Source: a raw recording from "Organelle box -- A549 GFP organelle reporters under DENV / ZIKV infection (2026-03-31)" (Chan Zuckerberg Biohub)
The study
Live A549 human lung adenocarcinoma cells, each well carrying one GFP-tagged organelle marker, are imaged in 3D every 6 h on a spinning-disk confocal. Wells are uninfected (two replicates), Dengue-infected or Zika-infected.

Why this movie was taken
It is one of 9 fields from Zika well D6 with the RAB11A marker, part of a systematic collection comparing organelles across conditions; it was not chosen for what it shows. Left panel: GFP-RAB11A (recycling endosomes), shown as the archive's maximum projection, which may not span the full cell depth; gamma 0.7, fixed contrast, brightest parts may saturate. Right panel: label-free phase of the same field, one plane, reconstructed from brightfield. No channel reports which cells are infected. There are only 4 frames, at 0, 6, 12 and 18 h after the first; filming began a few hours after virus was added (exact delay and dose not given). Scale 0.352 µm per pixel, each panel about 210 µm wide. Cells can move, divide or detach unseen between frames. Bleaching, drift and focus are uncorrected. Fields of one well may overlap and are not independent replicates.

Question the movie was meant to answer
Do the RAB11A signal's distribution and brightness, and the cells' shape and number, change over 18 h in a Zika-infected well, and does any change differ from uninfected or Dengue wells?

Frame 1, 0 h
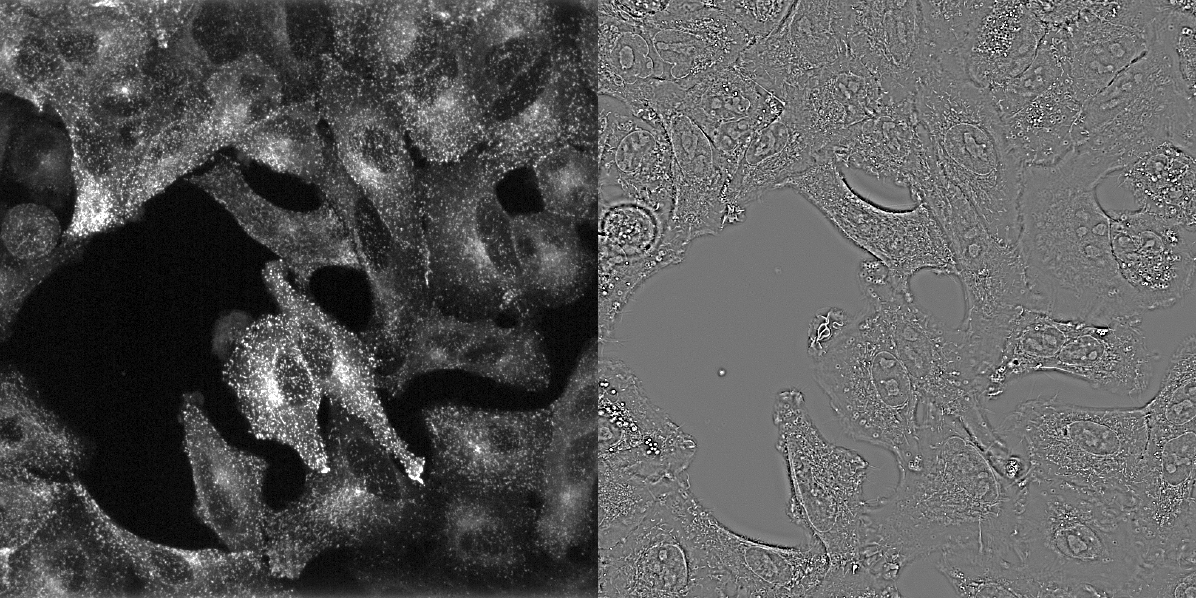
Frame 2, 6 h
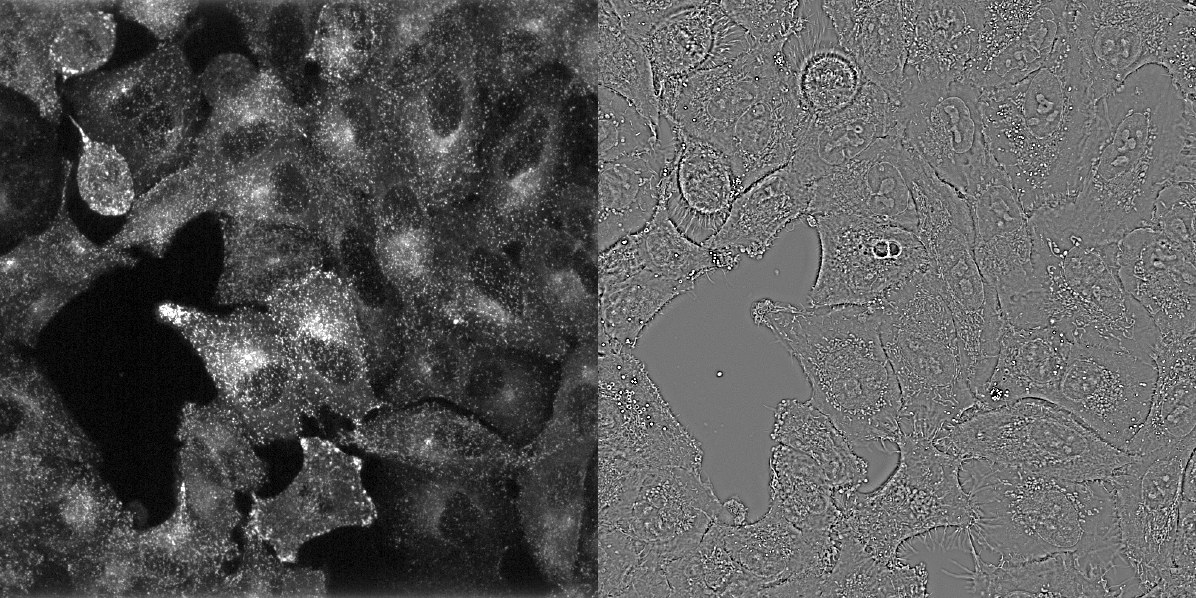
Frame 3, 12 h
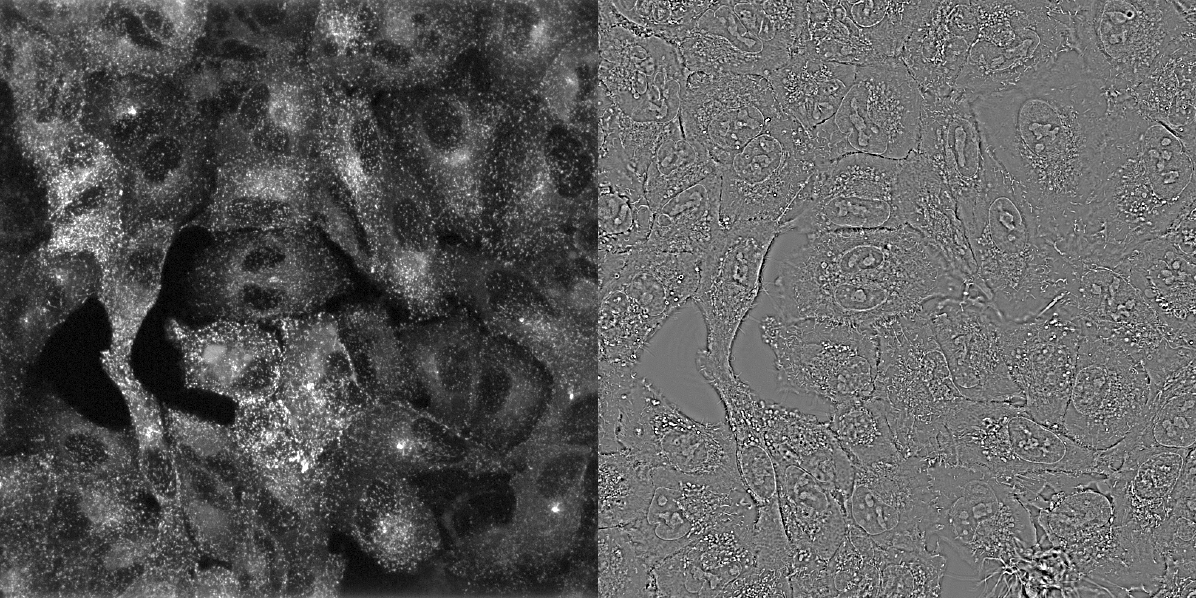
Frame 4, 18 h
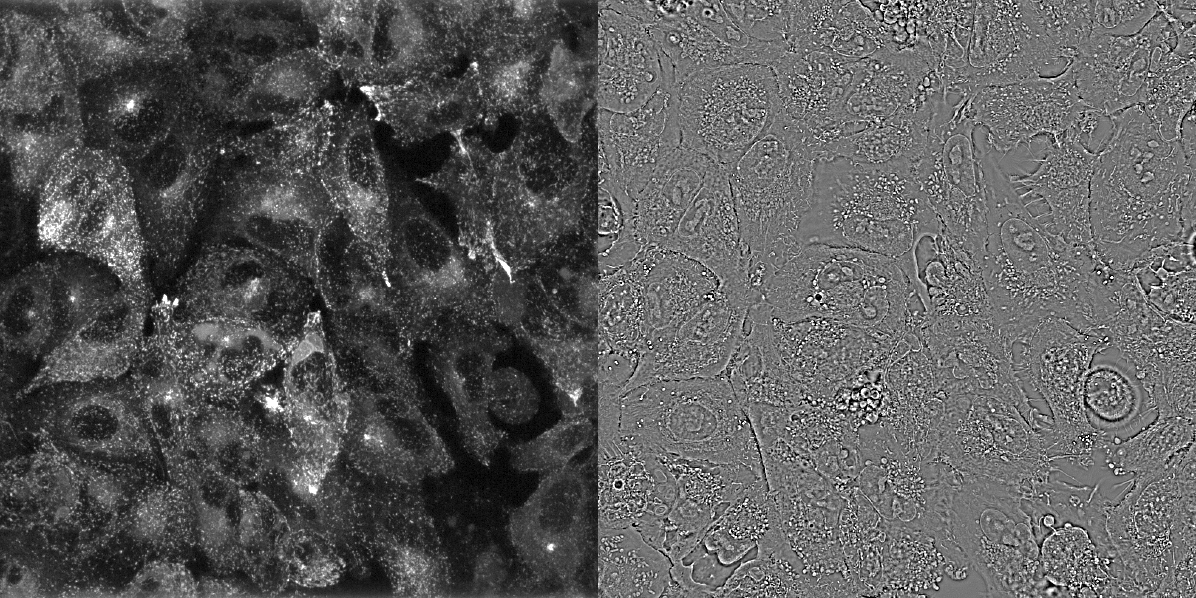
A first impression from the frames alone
Diffuse haze becomes sharply rimmed, angular RAB11A bodies divided by thin bright lines. A faint smooth haze at 12 h is followed, in what is probably the same cell, by a filled angular body at 18 h with brighter borders and a dividing line. Fainter ring-like outlines lie around the nucleus below it. A moderately bright interior with brighter rims suggests a limiting membrane carrying RAB11A around RAB11A-containing material. An enlarged vacuole with a RAB11A coat would have a dark lumen instead. Possible readings are stacked membrane sheets, autophagic enclosure of the smooth patch, or folded plasma membrane between overlapping cells. It is the least ordinary RAB11A shape in the movie.

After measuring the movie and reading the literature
One sharply outlined RAB11A-filled body beside a nucleus
At the last time point, one cell in a Zika-infected well shows a smooth, sharp-edged, two-part body bright in the RAB11A marker next to its nucleus; three partly similar bodies lie in another field of that well, but what they are, and whether the virus causes them, is untested.

What cannot be settled comes first. The claim that this is a membrane-bound RAB11A compartment needs z-slices, a soluble-GFP control, an ER or viral marker and faster imaging. None is available here, no channel reports infection, and my three detectors found no difference between conditions.

What is seen: at 18 h, one cell of this field holds one angular, two-lobed body between its tip and its nucleus. Its interior is brighter and much less grainy than the cell's cytoplasm (CV 0.13 and 0.17 against 0.44), and its septum and nucleus-facing edges are brighter than the filling. The other edges are weakly rimmed or not clearly rimmed. The label-free panel draws lines on the same borders, and the two panels align best within one pixel, although the correlation is small (r = 0.137). So noise, saturation and display scaling are unlikely sources. The maximum projection is different: it could stack a neighbour's edge over this cell and make lines and filling appear as one object. The single-plane phase picture does not exclude that, because overlapping borders would show there too.

The proposed history is weaker. The obvious 12 h haze belongs to the left neighbour, which still has its haze at 18 h. The right-hand cell has only a fainter patch that may or may not be the precursor.

The full form appears in 1 cell and in none of the 5 other movies. A looser form, smooth and filled with a phase outline but only weak one-sided rims, appears as 3 bodies in 2 areas of one other field of the same well. One lies beside a clear dark vacuole (medians 36 against 17). No such body was recognised in three non-Zika fields. That is 2 of 3 Zika fields against 0 of 3, by eye, unblinded, with all Zika fields from one well. It cannot support a virus effect. Dark vacuoles were recognised by eye in the three Zika fields at 18 h, not in the others at 18 h; vacuolisation by Zika is already known.

I favour an organelle-poor cytosol pocket between membranes (40%), ahead of a cell overlap or fold (30%), a viral replication compartment (15%) and a true RAB11A-enclosing compartment (10%). Against my choice, no dark vacuole is obvious in the body's own cell, and the phase measurement does not class the lobes as smooth.

The nearest paper I opened reports one-sided replication clusters in Zika-infected A549 cells. Only the RAB11A shape is left as new, in one cell. No paper accompanies the record, and Monel 2017 could not be opened.

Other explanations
(1) Overlap or fold of a neighbouring cell or plasma membrane, about 30%. For: crowded cells, GFP and phase lines together, a septum like a cell border, and a maximum projection that stacks layers. Against: the body lies within the bright cell's outline against the nuclear zone; a rounded closed filled body occurs in ZIKV_7. Not excluded. (2) Perinuclear flavivirus replication compartment or condensed ER, about 15%. For: juxtanuclear, described in A549. Against: no passage read describes angular, septate bodies; GFP-smooth patches are common in controls. (3) Membrane-bound compartment enclosing and coated by RAB11A (autophagic or sheets), about 10%. For: filling plus rim. Against: incomplete rim, no second marker. (4) Ordinary RAB11A-coated vacuole: disfavoured, interior is bright. (5) Noise, saturation or display: disfavoured by the independent phase outline. About 5% other.

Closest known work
Nearest opened: PMC13288479 (passages): West Nile and Zika replication vesicles cluster on one side of the nucleus in A549 inside a vimentin cage. Same: cell line, virus, juxtanuclear place. Differs: other markers; no Rab11 in the shown passages. Left as new: only the RAB11A-filled, sharply rimmed, septate shape, in one cell. 
Others: PMC6971992 (opened, passages): review of ER-derived vacuoles and paraptosis-like death in Zika-infected cells, citing Monel 2017; matches the dark vacuoles, not the filled bodies. PMC5470047 (Monel 2017): tried, not in the open collection, unread. PMC7508361 (opened, passages): vacuolisation in Zika-infected myoblasts. PMC10754076 (opened, passages): flavivirus ER clusters merge into perinuclear compartments live; different marker. PMC13517270 (opened, passages): juxtanuclear toroidal ER-recruiting compartment; different shape and marker. PMC8699624 (opened): no match for Rab11, recycling, A549 or exclude. PMC9124743 (opening only): coronavirus and Rab11 recycling endosomes; different virus.

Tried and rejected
All against a Zika-specific claim: (a) GFP-smoothness detector, candidates per movie: ZIKV_5 18, ZIKV_6 21, DENV_2 12, uninfected1_3 15, uninfected2_5 41 (only the 60 largest of 107 were pictured; ZIKV_7 not included). (b) With phase smoothness over each patch: 2 hits, both in ZIKV_5 (frames 1 and 3), main body missed, so its nulls are not evidence; GFP-smooth counts at 18 h were 29, 38, 24 (Zika), 29 (Dengue), 32, 42 (uninfected). (c) Per-pixel version: main body missed again at frame 4; 18 h counts 4, 1, 4 (Zika), 4 (Dengue), 1, 3 (uninfected), no difference; 40 of 58 candidates were pictured. It recovered the 12 h haze and the ZIKV_7 bodies. (d) Edge polarity in phase: too variable to decide. (e) ZIKV_7 'dark lumen' box (median 11) is withdrawn as a vacuole value: the box overlaps granular and possibly nuclear material; the clean vacuole beside (243,126) gives 17. (f) Bright-rimmed zones in ZIKV_7 at (185,471), (248,368) look like nuclei in contracted cells: not counted. (g) Stacked lines in ZIKV_6 (143,419): look-alike only. Dark vacuoles were not counted with a calibrated detector, and the early frames of DENV_2 and uninfected2_5 were not viewed whole.

